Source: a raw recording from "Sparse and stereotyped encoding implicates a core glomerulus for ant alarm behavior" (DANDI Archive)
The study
The authors image odour-evoked calcium signals in the antennal lobe, the brain's first smell centre, of living clonal raider ants (Ooceraea biroi). They ask how alarm pheromones are represented across glomeruli and how alike this is between individuals. Alarm pheromones, general odorants and a paraffin oil control were each given to ants in separate recordings.

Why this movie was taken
It is one trial of the unilateral alarm pheromone set, not chosen for what it shows. A worker 97-104 days into adulthood received 3% 4-methyl-3-hexanol for 5 s, from 2.3 to 7.3 s. Olfactory sensory neurons express GCaMP6s (ObirOrco-QF2, 15xQUAS-GCaMP6s); their axons end in glomeruli and brighten as calcium rises. Two-photon, right antennal lobe; up is lateral, right is anterior, though the picture may be rotated or mirrored. 40 volumes, about 1.2 s apart, 0 to 47.18 s; 0.385 µm per pixel. Each frame is a maximum projection of 8 planes (35-140 µm deep), so depth is lost. Left: fluorescence, dim planes brightened, fixed contrast. Right: largest dF/F among planes against the first two volumes, black (0% or less) to white (+259%); falls are not shown. Sideways movement was corrected per plane; remaining movement or depth drift can cause speckle, patches or bright edges on the right. Bleaching was not corrected.

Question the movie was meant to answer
Does fluorescence change in the antennal lobe around the odour, and if so where, when and for how long?

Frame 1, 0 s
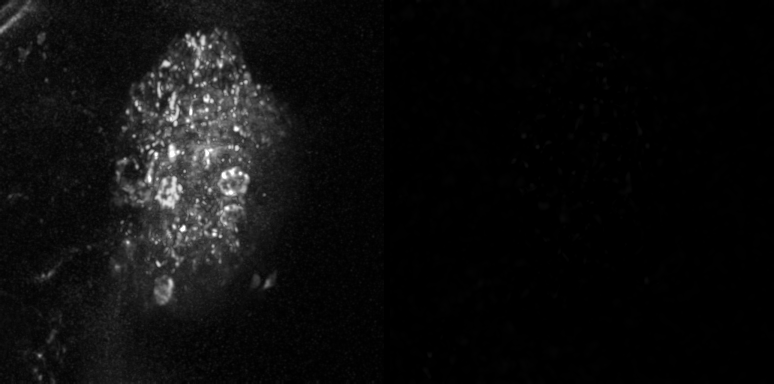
The antennal lobe is at rest before the odour, with its sensory axons visible through the calcium-dependent and expression-dependent baseline glow of GCaMP6s. Olfactory sensory neurons sit in the antenna and send axons through the antennal nerve into this lobe. In insects generally, neurons sharing a receptor converge on the same glomerulus, where they excite projection neurons and local interneurons; ants have roughly 500 glomeruli. Only the Orco-expressing sensory neurons carry the sensor here, so the movie reports input to the glomeruli, not the output of projection neurons.

The axons and terminals fill an elongated lobe with bright puncta and short strands. A few glomeruli stand out as rings or rosettes with darker cores, which fits the hymenopteran pattern of sensory terminals concentrated in the glomerular rim. Brightness differences at this stage probably reflect expression, axon density and resting calcium together, so they do not identify responsive glomeruli.

The dF/F map is almost black, with faint scattered specks, but this volume is part of its own baseline, so it cannot rule out spontaneous activity. In 2.3 s the alarm pheromone arrives, testing whether receptor activation raises calcium in a few glomeruli or across many.

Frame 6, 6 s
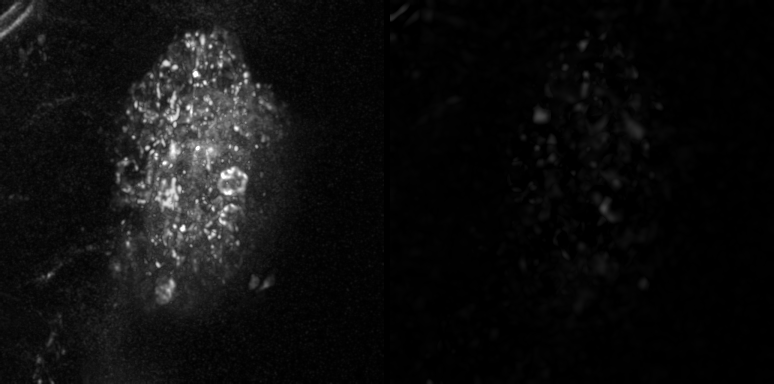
The sensory neurons may be starting to respond to the alarm pheromone, but weakly and in few places. By 6 s, 3.7 s after nominal odour onset, dF/F shows a few compact patches that were not distinct a volume earlier: one on each flank of the lobe's lateral half and one near the ring-shaped glomeruli. Glomerulus-sized patches fit receptor activation depolarising axons and opening calcium channels in their terminals. Odour transit and the slow rise of GCaMP6s could explain the lag.

The fine speckle that appeared near 2 s is weaker evidence. It coincides with odour onset, but the rosette glomerulus lost its sharp outline at the same time, and the arc outside the lobe also entered dF/F, so a small depth shift probably contributes. The patches appear in a single volume so far and could share that cause. Most of the lobe stays near baseline, which argues against strong, lobe-wide activation so far.

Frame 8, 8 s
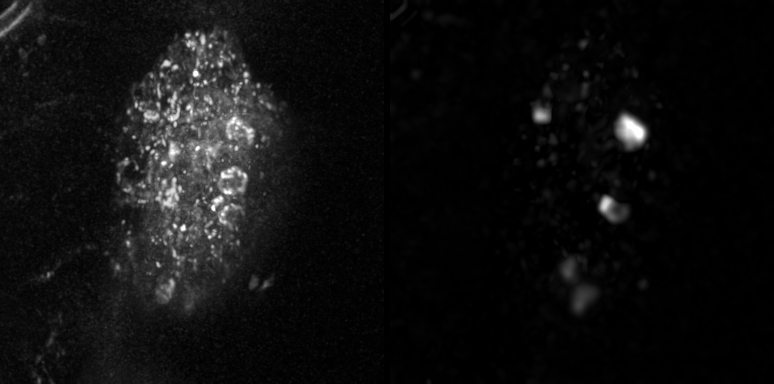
The alarm pheromone is now driving sensory input into a sparse set of glomeruli. The three patches seen at 6 s persist and intensify while the surrounding speckle does not, so the earlier worry that they were a depth shift now looks unlikely. The anterior-flank glomerulus rises fastest, reaching the top of the dF/F scale, and its terminals emerge in raw fluorescence as a rosette. This fits calcium entering axon terminals concentrated in the glomerular rim, as in honeybees, where sensory axons keep mainly to the outer region of each glomerulus (PMC4148592).

Beside the ring-shaped glomerulus, its neighbour brightens as a crescent, while the ring itself, bright at rest, stays dark in dF/F; resting brightness does not predict tuning. The small posterior-flank patch was the strongest of the three at 6 s and has now been overtaken, but it is still climbing, to about 160%, and its raw fluorescence has doubled, so it is a responder too. Two fainter patches, at about 60%, have appeared toward the medial end. These differences may reflect receptor sensitivity or axon density.

The strongest signal is still growing after nominal odour offset at 7.3 s, probably because of lingering odour, delivery delay and slow GCaMP6s kinetics.

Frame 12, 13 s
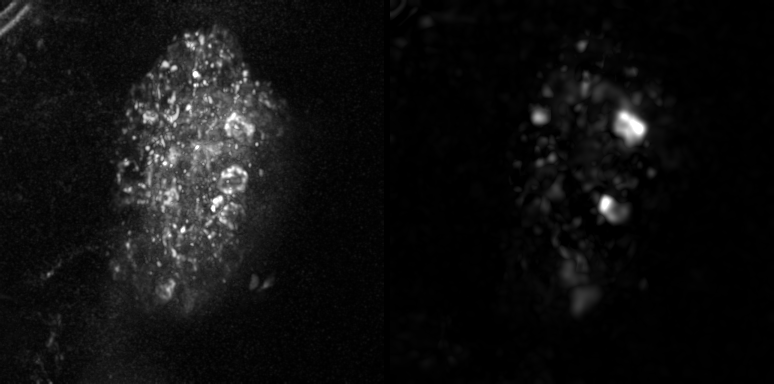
The responding sensory neurons hold calcium high in the same few glomeruli well after the odour pulse, rather than recruiting clear new ones, and most of them top out together. The anterior-flank glomerulus peaks at about 10-11 s, filling the top of the dF/F scale, then begins to dim by 12-13 s, its plateau breaking into two bright lobes. The bright end of the crescent beside the ring glomerulus reaches its top at the same time but holds it to 13 s. The posterior-flank patch peaks near 175% at about 10 s and has slipped to about 145%, and the two medial patches have lost about a quarter of their peak. This shared rise and turn marks these smaller patches as odour responses as well.

By 13 s, nominal offset was 5.7 s earlier. GCaMP6s usually decays within a few seconds, so its slowness alone probably does not explain this; residual odour or continued receptor firing may contribute. Different time courses within one lobe could reflect receptor affinity or adaptation.

The fine speckle spreading through the lobe at 12-13 s is probably tissue movement, since posterior ring outlines soften and specks also appear outside the lobe. It is not good evidence for broad recruitment.

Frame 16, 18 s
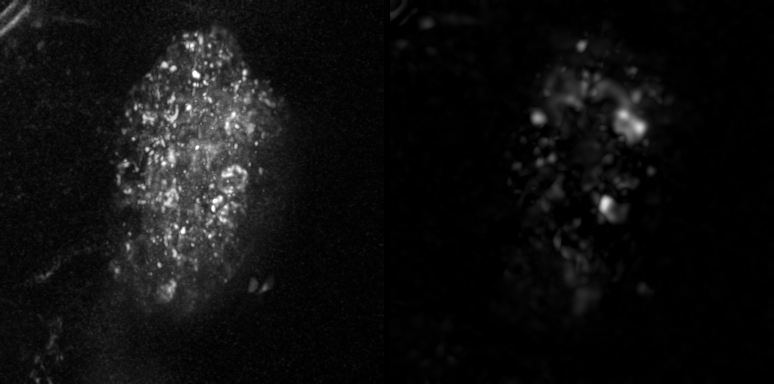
The sensory input to the responding glomeruli is now winding down, but slowly and without new strong recruitment. The anterior-flank glomerulus loses calcium steadily from 13 to 18 s, and its rosette fades in raw fluorescence. As its dF/F drops below the top of the scale, a dim core appears inside a brighter rim, so the two lobes noted at 13 s are probably the strongest parts of that rim, where the terminals concentrate. The neighbour of the ring glomerulus holds its brightest end until about 17 s, then dims slightly, while the posterior-flank patch falls from about 145% to 110% and the medial patches fade. About 11 s after nominal offset, both main glomeruli remain well above baseline, again suggesting residual odour or prolonged receptor firing; bleaching could contribute to the decline.

Faint curved bands strengthen in the lateral lobe, one leading to the anterior-flank glomerulus. They appear as the speckle across the whole lobe grows and stop growing when it does, and raw fluorescence there does not rise along the band to the glomerulus. Depth drift is therefore the likelier cause, though late, weak activity in axons or terminals is not excluded.

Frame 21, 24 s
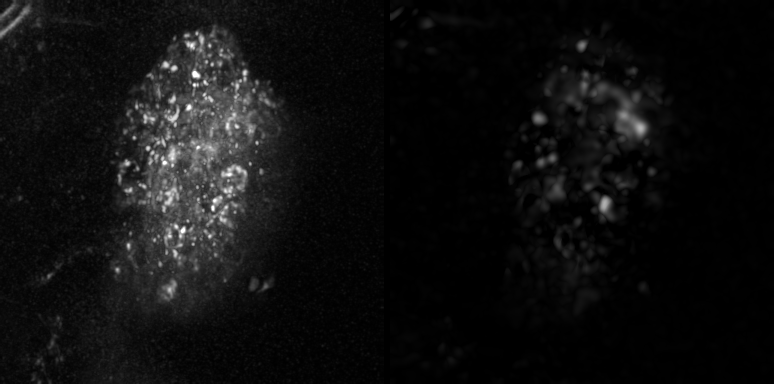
The responding sensory neurons keep losing calcium, but slowly, and no clear new glomerulus joins. The anterior-flank glomerulus dims steadily from 18 to 24 s, with one end of its rim outlasting the rest. In the neighbour of the ring glomerulus, the weaker arm of the crescent fades more than its bright end. The posterior-flank patch falls by about a quarter, in step with the crescent's bright end, as expected if its sensory terminals are also recovering from the odour. The medial patches are nearly lost.

About 17 s after nominal offset, the two main glomeruli remain clearly above baseline. A decline spread over more than 10 s is much slower than GCaMP6s alone usually allows, so odour clinging to the antenna or tubing, or slow receptor shut-off, probably keeps some input going. In fly larvae, some odorants hold one receptor type active long after the odour is gone (PMC4735300). Bleaching would exaggerate the fall, not create this persistence.

The curved band leading to the anterior-flank glomerulus weakens at 21 s and returns by 23-24 s, as that glomerulus blurs. This favours small depth movements over late axonal activity. The diffuse patch in the posterior lobe is similarly uncertain.

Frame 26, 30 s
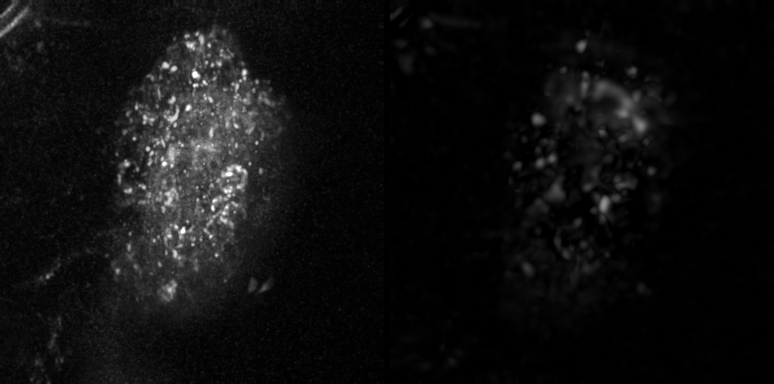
The alarm pheromone's sensory input continues to fade, most clearly in the anterior-flank glomerulus, whose last bright rim segment dims gradually from 24 to 30 s. About 23 s after nominal offset it is still above baseline, as is the bright end of the crescent beside the ring glomerulus, which falls more slowly. These unequal declines fit receptor neuron types that shut off at different rates, or differ in sensitivity to a trace of lingering odour, but movement now limits how finely they can be compared.

The posterior-flank patch also goes on falling, from about 80% to 55%, less than a third of its peak. That supports odour-driven calcium in its terminals. The small spots nearby behave differently: they hold steady and do not recover, so a lasting depth offset more likely keeps them up.

A single punctum beside the anterior-flank glomerulus brightens abruptly at about 25 s and fades over the next several seconds. It could be a brief burst in one axon branch or a terminal sliding into focus; nothing around it joins in.

The curved band now rivals the fading glomerulus, yet the ring glomerulus loses its outline at 29-30 s while patches strengthen around it. Drift therefore remains the likelier cause than late recruitment.

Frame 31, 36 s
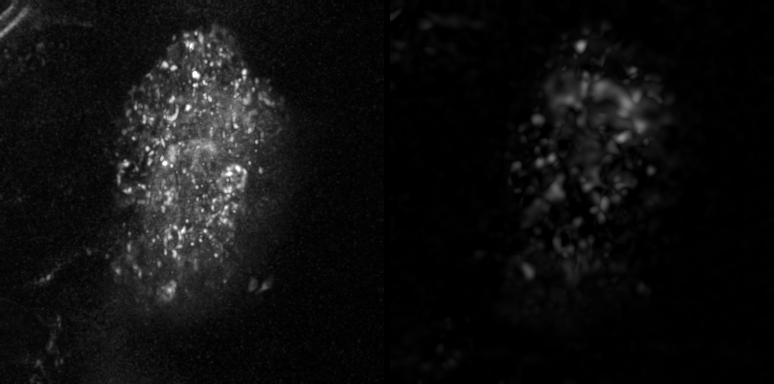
The odour-driven input is now close to its end, while slower changes unrelated to the pulse make up more of the dF/F map. About 29 s after nominal offset, the terminals in the anterior-flank glomerulus hold only a faint excess of calcium. The bright end of the crescent beside the ring glomerulus, which had outlasted it, also dims and breaks into small pieces by 36 s, and the posterior-flank patch is down to about a quarter of its peak. All three therefore decline, as expected if residual odour or receptor firing is running out, with bleaching possibly adding to the fall.

A small spot on the edge of the anterior-flank glomerulus brightens at 31-33 s and persists while the rest of that glomerulus goes on fading. Its abrupt, late appearance fits a shift in focus better than new recruitment.

A second curved band strengthens toward the posterior side of the lateral lobe. Both bands persist while the ring outline sharpens at 33-34 s and softens again, so brief focal movements alone do not explain them. Their strength follows the speckle across the lobe rather than the responding glomeruli, which favours slow depth drift, though weak, late axonal calcium remains possible.

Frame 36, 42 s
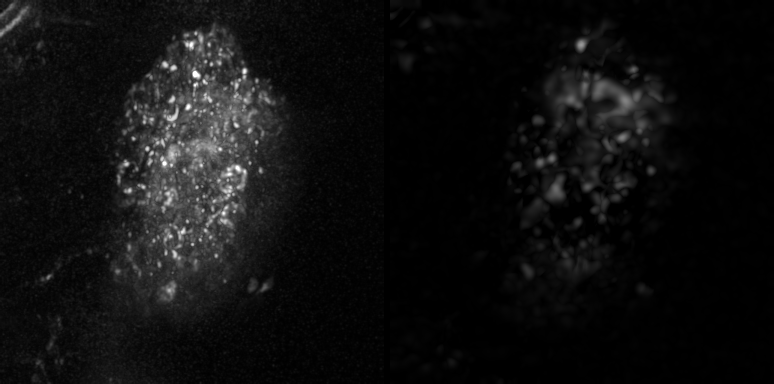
The alarm pheromone response has nearly run out, and the lobe is now in a slow, mostly unchanging state. About 35 s after nominal offset, the anterior-flank glomerulus keeps only a weak trace that fades further after 40 s. Beside the ring glomerulus, the remnants of the crescent persist as small, petal-like pieces without recovering, so sensory calcium in the two main responders shows no sign of a second rise.

The curved band in the lateral lobe persists and, by 40-42 s, hooks around a dark core. That shape could be a glomerular rim with weak, late calcium in its terminals. However, its blurred outline lacks a clear new rosette in raw fluorescence, so tissue displaced in depth remains at least as plausible. Bleaching alone would lower the signal and could not create the band. The diffuse posterior patch strengthens slightly around 40-41 s, while a small medial spot and a faint ring fade, a mixed pattern that fits slow drift better than renewed odour input.

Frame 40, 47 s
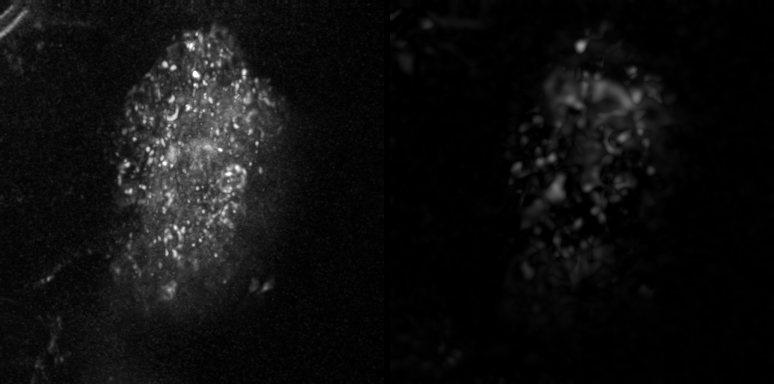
The sensory input evoked by the alarm pheromone does not return, and the lobe ends the trial in a slowly drifting state, about 40 s after nominal odour offset. The petal-like remnants beside the ring glomerulus fade a little further, and the posterior-flank patch rests near 20%, with no second rise. A thin arc near the anterior-flank glomerulus is slightly clearer from 44 s, but it remains far below that glomerulus's peak and does not build into a second response.

The hook in the lateral lobe loses definition by 47 s as its lower arm thins, which weakens the suggestion at 42 s of an active glomerular rim. Signal outside the lobe also strengthens, again favouring depth drift, though weak axonal calcium cannot be excluded.

Over the whole trial, the response is sparse: two strong glomeruli, a smaller posterior-flank glomerulus and two weak medial patches rise within seconds of odour onset, top out together at about 10-11 s, some 3 s after nominal offset, and decay at different rates over tens of seconds. One trial without the paraffin oil control cannot show how specific this is to the pheromone.

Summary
Olfactory sensory neurons carry odour signals from the antenna to glomeruli in the antennal lobe, where GCaMP6s in their terminals reports calcium entry. At rest (0 s) the lobe shows only baseline fluorescence. After 4-methyl-3-hexanol is given at 2.3 s, calcium rises in a few glomerulus-sized patches by about 6 s. By 8 s two main responders stand out: an anterior-flank glomerulus, whose terminals emerge as a rosette in raw fluorescence, and a crescent beside the ring glomerulus. A smaller posterior-flank glomerulus (about 175% at its peak) and two weak medial patches (about 65-70%) accompany them.

All of these top out at about 10-11 s, some 3 s after nominal offset at 7.3 s. The anterior-flank glomerulus then declines, as do the posterior-flank and medial patches, while the crescent's bright end holds until about 17 s. Both main glomeruli and the posterior-flank one are still above baseline at 24 s and far down by 36 s; the medial patches have nearly gone by 24 s. No second response follows. Later bands and speckle persist to 47 s, probably largely through depth drift, though weak late axonal calcium remains possible.

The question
Answered for this trial, except for specificity. Yes, sensory terminals brighten after the odour, from about 6 s, strongly in two glomeruli, clearly in the posterior-flank one and weakly in the medial patches; the contrast between 0 and 8 s shows this best. The frames at 24 and 36 s show decay over tens of seconds, but drift and bleaching blur its exact end. A second trial of the same odour in this ant shows the same five patches peaking at the same time, without the lasting curved bands, which supports both the responders and the reading of the bands as drift. Falls are not displayed, so inhibition cannot be judged, and weak activity could hide in the speckle. Without the paraffin oil control, pheromone specificity is not established.

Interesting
1. The response outlasts the pulse: both main glomeruli remain raised at 24 s, nearly 17 s after offset. Receptor firing may continue, or odour may linger; in fly larvae some odorants keep one receptor type active long after exposure (PMC4735300). I am confident of the persistence, not its cause. Measuring odour with a photoionisation detector while recording from antennal sensilla would separate these.

2. The responders rise together but decay differently: the anterior-flank glomerulus is at half its displayed peak by about 19 s, the posterior-flank one by about 23 s and the crescent's bright end only by about 29 s. Receptors may differ in sensitivity or adaptation, or presynaptic inhibition may differ. Moderately sure, since movement affects all three and the strongest two reach the top of the scale. Repeated trials across concentrations, with GABA receptor blockers, would test this.

3. The ring glomerulus, bright at rest, stays dark in dF/F at 8 s beside its responding neighbour. High baseline could mean strong expression or resting calcium, either of which could compress dF/F, or its receptor may not detect this odour. Fairly sure of the contrast, unsure of the reason. An odour panel, plus a calcium-insensitive reference fluorophore, would help.

4. In this same ant, a trial of the ketone alarm pheromone 4-methyl-3-heptanone, at a higher concentration, drives the crescent's site strongly but the anterior-flank site only weakly. Earlier work in this species describes two alarm-sensitive glomeruli, one broad and one that does not respond to this ketone (PMC11265976). The match is a guess, since glomerular identity was not mapped here; registering the lobe to an atlas would test it.

